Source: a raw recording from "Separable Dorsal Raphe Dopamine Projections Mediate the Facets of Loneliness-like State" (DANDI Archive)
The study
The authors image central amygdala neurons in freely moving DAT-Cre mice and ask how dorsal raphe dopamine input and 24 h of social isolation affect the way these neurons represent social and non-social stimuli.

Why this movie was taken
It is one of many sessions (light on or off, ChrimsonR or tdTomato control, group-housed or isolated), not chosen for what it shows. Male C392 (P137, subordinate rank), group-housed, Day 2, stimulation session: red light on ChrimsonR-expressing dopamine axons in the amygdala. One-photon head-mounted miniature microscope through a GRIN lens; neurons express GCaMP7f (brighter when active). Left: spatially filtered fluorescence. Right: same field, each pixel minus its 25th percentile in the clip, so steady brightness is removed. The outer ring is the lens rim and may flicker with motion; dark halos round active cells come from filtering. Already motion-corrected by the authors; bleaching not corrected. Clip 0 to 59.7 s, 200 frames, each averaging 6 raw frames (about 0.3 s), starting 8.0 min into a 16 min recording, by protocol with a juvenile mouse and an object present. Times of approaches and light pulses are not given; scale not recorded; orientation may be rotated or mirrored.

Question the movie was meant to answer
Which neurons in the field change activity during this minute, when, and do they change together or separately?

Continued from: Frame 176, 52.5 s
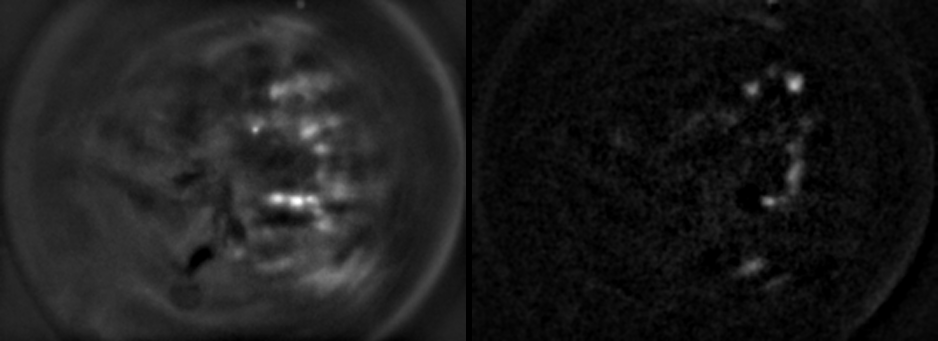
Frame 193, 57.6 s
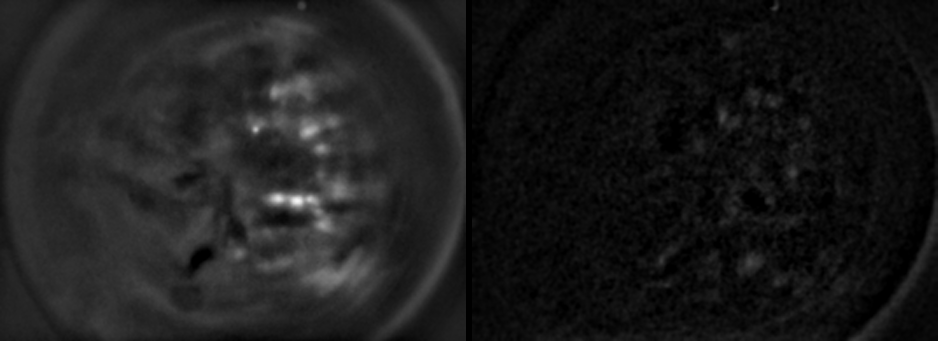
The broad episode ends in a relay of smaller responses across the larger gap, and the population then falls back towards its quiet state. The late joiner dims steadily from about 52.5 s and is weak by about 55 s. As it fades, the group's leading edge cell fires again: it jumps at 53.4 to 53.7 s to about half its earlier height, its fourth burst of the minute, and this time its usual follower does not respond. A compact neighbour strengthens to about 55.2 to 55.8 s. A third, on the group's other side, is clearest at 55.8 s; movement distorts that frame, but the signal is still present at 56.7 s. All are faint by 57.6 s. These weaker, staggered bursts fit a waning shared drive reaching cells with different thresholds, or separate inputs.

The band along the gap contracts by 54.3 to 55.2 s to one compact, slowly fading spot at the set-off cell, so it probably included that active soma as well as briefer surrounding activity. The row's remaining signal declines over several seconds, as slow calcium clearance would give. Across the dark strip near the lens edge, a weak signal outlasts most others.

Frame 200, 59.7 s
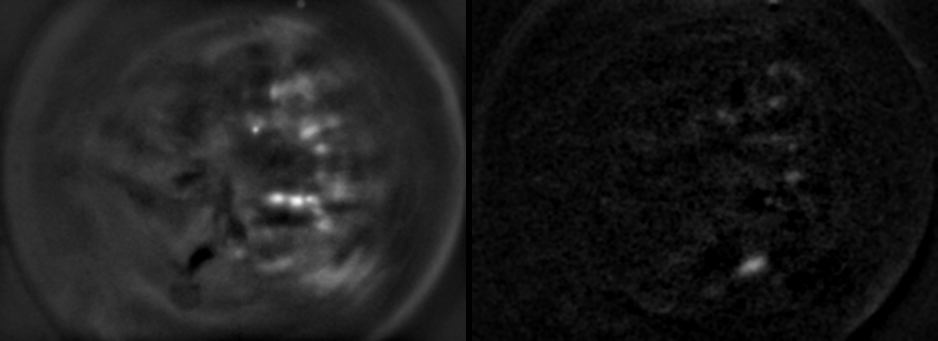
A single source across the dark strip, near the lens edge, becomes active again while most neurons stay near baseline. It is the cell that rose slowly at 11 s and again at 50.4 s. The weak signal left there at 57.6 s was not simply fading: it edges up to about 58.2 s, then strengthens to 59.4 s and stays high to the end, its brightest of the minute. It is clear at 58.8 s, when the rim is quieter than at 57.6 s, so movement is an unlikely cause. The climb over more than a second suggests continued spiking in a cell or its processes, with the elongated shape probably partly due to distortion at the lens edge.

The set-off cell beside the larger gap stays weakly raised, the row's somata remain low, and faint late signals across the gap are provisional. This selective activity favours local input or release from inhibition over a field-wide drive.

Over the minute, the neurons alternated between shared episodes, some starting almost together and some staggered, and separate firing. Without stimulus and light-pulse times, the movie cannot assign either pattern to the juvenile, the object or the dopamine axons.

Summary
Central amygdala neurons are mostly GABAergic and can inhibit one another; in slices of the lateral part about 29% of tested pairs were connected, and one cell could halt another's firing [PMC5364643]. Their firing therefore reflects the balance of excitatory input, local inhibition and modulators such as dopamine. Dorsal raphe dopamine axons can also excite them quickly with glutamate [PMC4752823]. Most calcium signals here rise within about one to two seconds and halve in about 1.5 to 3.5 s.

One neuron at the end of a short row was active from the start, surged with its row neighbours at about 2 s and tapered over more than 20 s. Two cells across the larger gap then fired in turn, from 9.9 and 10.8 s, and faded by 17 s. The second of them fired again by itself at 22.8 s. A neuron beyond the row's other end fired almost alone at 26.4 to 31 s. Staggered responses spread through several cells at 31 to 36 s, followed by near-quiet at 39 to 45 s. A second broad episode began in one cell at 46.2 s, recruited about six sources in both groups almost at once at 47.4 to 47.7 s and passed between cells until about 57 s. By 59.7 s one source near the lens edge dominated.

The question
The movie largely answers it for the visible cells, which can be located and timed, and they show both patterns. Separate firing is clearest in the end neuron's long taper, the gap cell at 22.8 s and the single neuron at 27.9 s. Near-simultaneous recruitment, within about half a second, occurs at about 2 s and most clearly at 47.4 to 47.7 s, when more cells started together than shuffled timing would predict. At 9.9 to 12.6 s and 31 to 33 s the onsets are instead spread over one to three seconds. Endings differ between cells, but mostly as expected from each cell's own calcium decay. The same few cells recur: the gap group's leading cell fires at 9.9, 31.2, 46.2 and 53.4 s, and its partner at 10.8, 22.8, 32.1 and 49.8 s. The early surge coincides with slight movement, so its weaker members are less certain, as are the faint signals at 38.1 and 59.7 s. The movie cannot link any response to the juvenile, the object or light on the dopamine axons, and one minute is too short for firm correlations.

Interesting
1. Row neurons keep some partners and change others. The middle and third cells fired together at about 2 s and at 47.7 s, while the end neuron joined only the first time and at 33 s fired without them, close in time to the set-off cell. Proximity alone may not define an ensemble. I am moderately sure, given possible spillover. Demixed traces and correlations across the full session would test it.

2. The gap pair fired in the same order three times, about 0.9, 0.9 and 3.6 s apart, but each also fired without the other, and the order is not beyond chance in this minute. Differing thresholds, separate inputs or local inhibition could each produce it. I am confident of the sequences and unsure of the cause. Lagged correlations over the whole session would test for structure; silencing selected cells, or slice recordings, would test inhibition.

3. The end neuron's signal took about 8 to 9 s to halve after its surge, several times longer than most neighbours. That suggests a persistent state from intrinsic excitability, sustained input or neuromodulation, though unusually slow calcium clearance in this very bright cell is possible. I am fairly sure of the duration, not of the mechanism. Alignment to behaviour and light pulses, blockade of dopamine and glutamate receptors and electrophysiology could separate these.

